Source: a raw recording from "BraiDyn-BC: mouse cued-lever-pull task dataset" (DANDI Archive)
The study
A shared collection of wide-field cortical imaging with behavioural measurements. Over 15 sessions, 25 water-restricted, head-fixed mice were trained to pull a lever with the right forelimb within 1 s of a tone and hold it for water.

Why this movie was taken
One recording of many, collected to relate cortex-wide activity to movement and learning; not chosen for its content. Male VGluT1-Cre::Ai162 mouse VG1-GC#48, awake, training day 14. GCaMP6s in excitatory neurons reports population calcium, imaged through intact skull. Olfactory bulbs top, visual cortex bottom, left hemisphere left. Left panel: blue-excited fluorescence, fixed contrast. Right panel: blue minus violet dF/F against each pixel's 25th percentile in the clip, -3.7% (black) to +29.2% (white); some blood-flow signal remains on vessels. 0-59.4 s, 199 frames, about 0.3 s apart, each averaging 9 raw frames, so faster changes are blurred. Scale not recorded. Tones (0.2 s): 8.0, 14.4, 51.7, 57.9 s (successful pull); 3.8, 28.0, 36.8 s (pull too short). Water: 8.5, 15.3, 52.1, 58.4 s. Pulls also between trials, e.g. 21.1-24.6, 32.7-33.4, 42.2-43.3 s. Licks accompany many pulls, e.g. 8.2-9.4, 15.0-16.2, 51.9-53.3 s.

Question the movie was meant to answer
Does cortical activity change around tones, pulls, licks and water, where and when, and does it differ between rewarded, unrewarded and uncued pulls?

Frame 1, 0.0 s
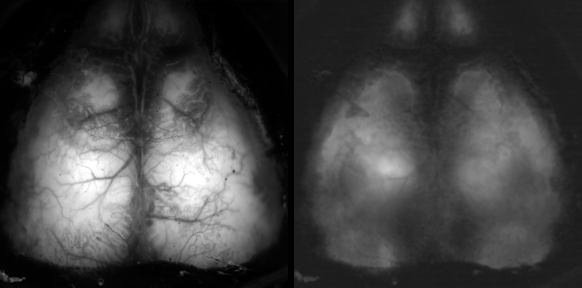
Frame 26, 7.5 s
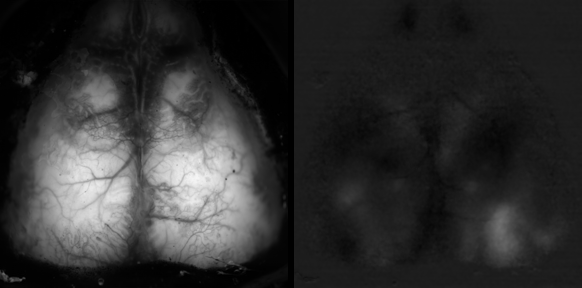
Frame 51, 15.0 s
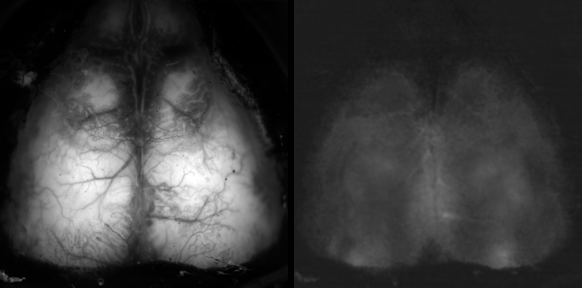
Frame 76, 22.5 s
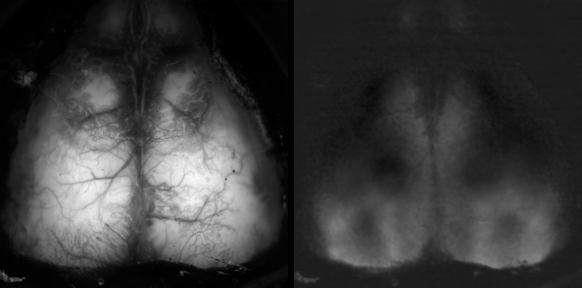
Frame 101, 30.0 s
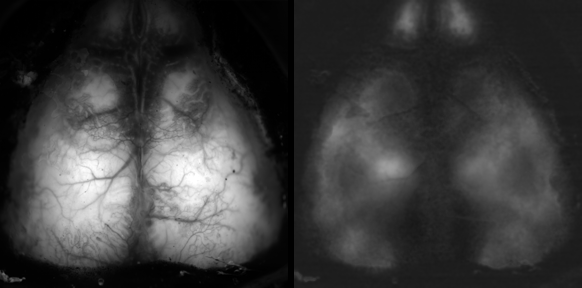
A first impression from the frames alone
Posterior bursts follow sensorimotor peaks by a fairly constant 1.5-3.3 s, like a rebound. The notes treat the visual bursts as spontaneous, yet the two listed series alternate closely. All eight bursts (2.7, 12.9, 22.2, 26.7, 32.1, 39.3, 46.8, 56.4 s) follow the nearest earlier limb peak (0.0, 10.2, 18.9, 24.6, 29.7, 37.8, 43.8, 53.7 s) by 2.7, 2.7, 3.3, 2.1, 2.4, 1.5, 3.0 and 2.7 s. Weaker posterior events fill several other gaps: the right visual patch at 7.5 s after 5.1 s, lateral visual patches at 36.0 s after 33.6 s, and the retrosplenial rise at 49.8 s after 47.7 s. The intervals come from the notes; the mechanism is inference. Visual cortex could rebound when movement-related drive or arousal falls, or the mouse could blink or shift gaze as it settles. Bursts lie near the middle of gaps only 3.6-5.7 s long, so chance spacing must be excluded. A purely vascular echo is less likely because bursts rise within 0.3-0.6 s.

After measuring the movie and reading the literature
Visual bursts in pauses; movement rebound not shown
In one clip brief bursts in visual cortex tend to fall a few seconds after each movement, but most of that regularity comes from short pauses, and the timing did not repeat in two other clips of the same mouse or in three other mice.

What could not be tested comes first: no eye, eyelid, pupil or violet-only data were available, so the trigger of the bursts is unknown, and each recording is one minute.

Between lever pulls, visual cortex in this mouse lights up on both sides, rising about 14-28% within roughly one 0.3 s frame and fading within about a second, with weaker midline retrosplenial and medial frontal activity. All eight listed bursts are present, also in blue fluorescence alone. Some show a ring with a dark centre or are much stronger on one side.

Are they a rebound after movement? The first reader's limb list left out several large limb peaks. With limb events found by rule, the spread of lags from the limb peak (0.81-1.06 s) is what random placement in limb-quiet time gives (0.83-1.18 s; p 0.34-0.45). The task restarts a 3-4 s wait after each pull, so pauses are short. Burst size does not grow with the preceding limb event, and two gaps, after 5.1 and 47.7 s, hold no clear burst.

Evidence the other way exists in this clip. Nine of 11 limb offsets are followed by a strong visual peak 1.2-3.3 s later, against 5.4 expected (p=0.022; 0.006-0.10 across thresholds). When small limb events are counted, the lag from limb end is tighter than random placement in the gap (SD 0.47 vs 0.82 s, p=0.037, 7 bursts); with a higher threshold it is not (p=0.59). Pooled limb-gap lags gave p=0.036. These are uncorrected.

It did not repeat. In the same mouse, 2 of 6 offsets on day 9 and 2 of 7 at rest were followed, below the shifted means of 3.6 and 3.4; in three other mice 5 of 11, 3 of 4 and 1 of 5. On day 9 visual peaks were about as frequent far from limb events (3 in 11.7 s) as soon after (3 in 13.5 s). The offset test found planted, every-event rebounds in every clip, so a strict rebound is unlikely there; a weak or occasional one is not excluded.

An anticipatory reading looked tight here (p about 0.02) but not when pooled (p 0.74). A tiny vertical image shift accompanies bursts and tracks brightness in 4 of 4 movies tested, probably registration bias.

The nearest known work is spontaneous bilateral activity in still mice (PMC6510533); saccade responses in mouse V1 suggest a trigger, by inference. The source paper does not describe the bursts in the parts read. Its 100 Hz eye video and full sessions are the decisive test.

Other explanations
(1) True rebound after movement: about 15%. For: 9 of 11 offsets followed here, gap-lag SD 0.47 s at low threshold. Against: 2 of 6 and 2 of 7 in the same mouse, no scaling.
(2) Bursts herald the next pull: about 8%. For: reader-list lead SD 0.58 s to next limb onset (p 0.025), 0.56 s to next pull (p 0.018, n=7). Against: chosen after looking; adding the weak 36.3 s burst gives SD 1.17, p 0.42; pooled pulls p 0.74, n=25.
(3) Eye movement, blink or twitch as trigger: compatible with the best explanation, perhaps 60% as its mechanism; needs the eye video, cannot be run here.
(4) Motion artefact: about 3%. A vertical image shift of 0.07-0.24 px accompanies the bursts in all regions. It tracks the brightness centre of mass in 4 of 4 movies tested, r -0.76 to -0.88, so probably registration bias (direction inferred, and the horizontal shift does not follow brightness clearly, r 0.09 in main). Too small to make 15-25% over smooth cortex (inference).
(5) Vascular echo: about 2%; bursts are sharp and bright in blue alone, but violet alone was not available.

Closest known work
Nearest: PMC6510533, passages opened: large bilateral spontaneous activity in mice holding still, without eye movements, less bilateral in monocular V1. Same: activity in stillness, V1 less symmetric. Differs: timing to movement not examined in the passages read.
PMC12307678, opened: same data; VISp and RSPagl follow pupil after pulls.
PMC5883328, passages opened: locomotion effect in V1 biphasic, depolarisation then hyperpolarisation; opposite late sign, voltage, running.
PMC9534749 and PMC10506534, passages opened: mouse visual neurons respond to saccades, also on a grey screen; single cells, eyes tracked; candidate trigger.
PMC9671502, passages opened: before self-initiated pulls limb cortex is most informative, visual cortex latest; weighs against the herald reading.
PMC13326863, abstract only: whisking with whole-body twitches and auditory cortex.
Left as new: only the clip-specific alternation of visual bursts with limb events, unreplicated here.

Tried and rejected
NOT RUN (data unavailable here): eye, eyelid and pupil; violet channel alone; whole sessions of all mice.
RUN: lag SD against shift, quiet-time and gap-matched nulls; several limb thresholds; near/far rates (the a check rates include time before the first limb event, so a check replaces them); amplitude scaling; planted-rebound positive control; pull anticipation; cross-correlation, -0.38 at +1.2 s and +0.09 at +2.7 s; motion.
PROCESSING: averaging 9 raw frames blurs changes under 0.3 s but cannot create 2 s lags. The 25th-percentile baseline sets amplitude, not timing. The blue-minus-violet step is excluded as the sole cause by blue alone. The 60 s excerpt with 8-9 bursts is the main risk: alternation could be an accident of the excerpt. ROIs were placed by eye; tests are uncorrected.

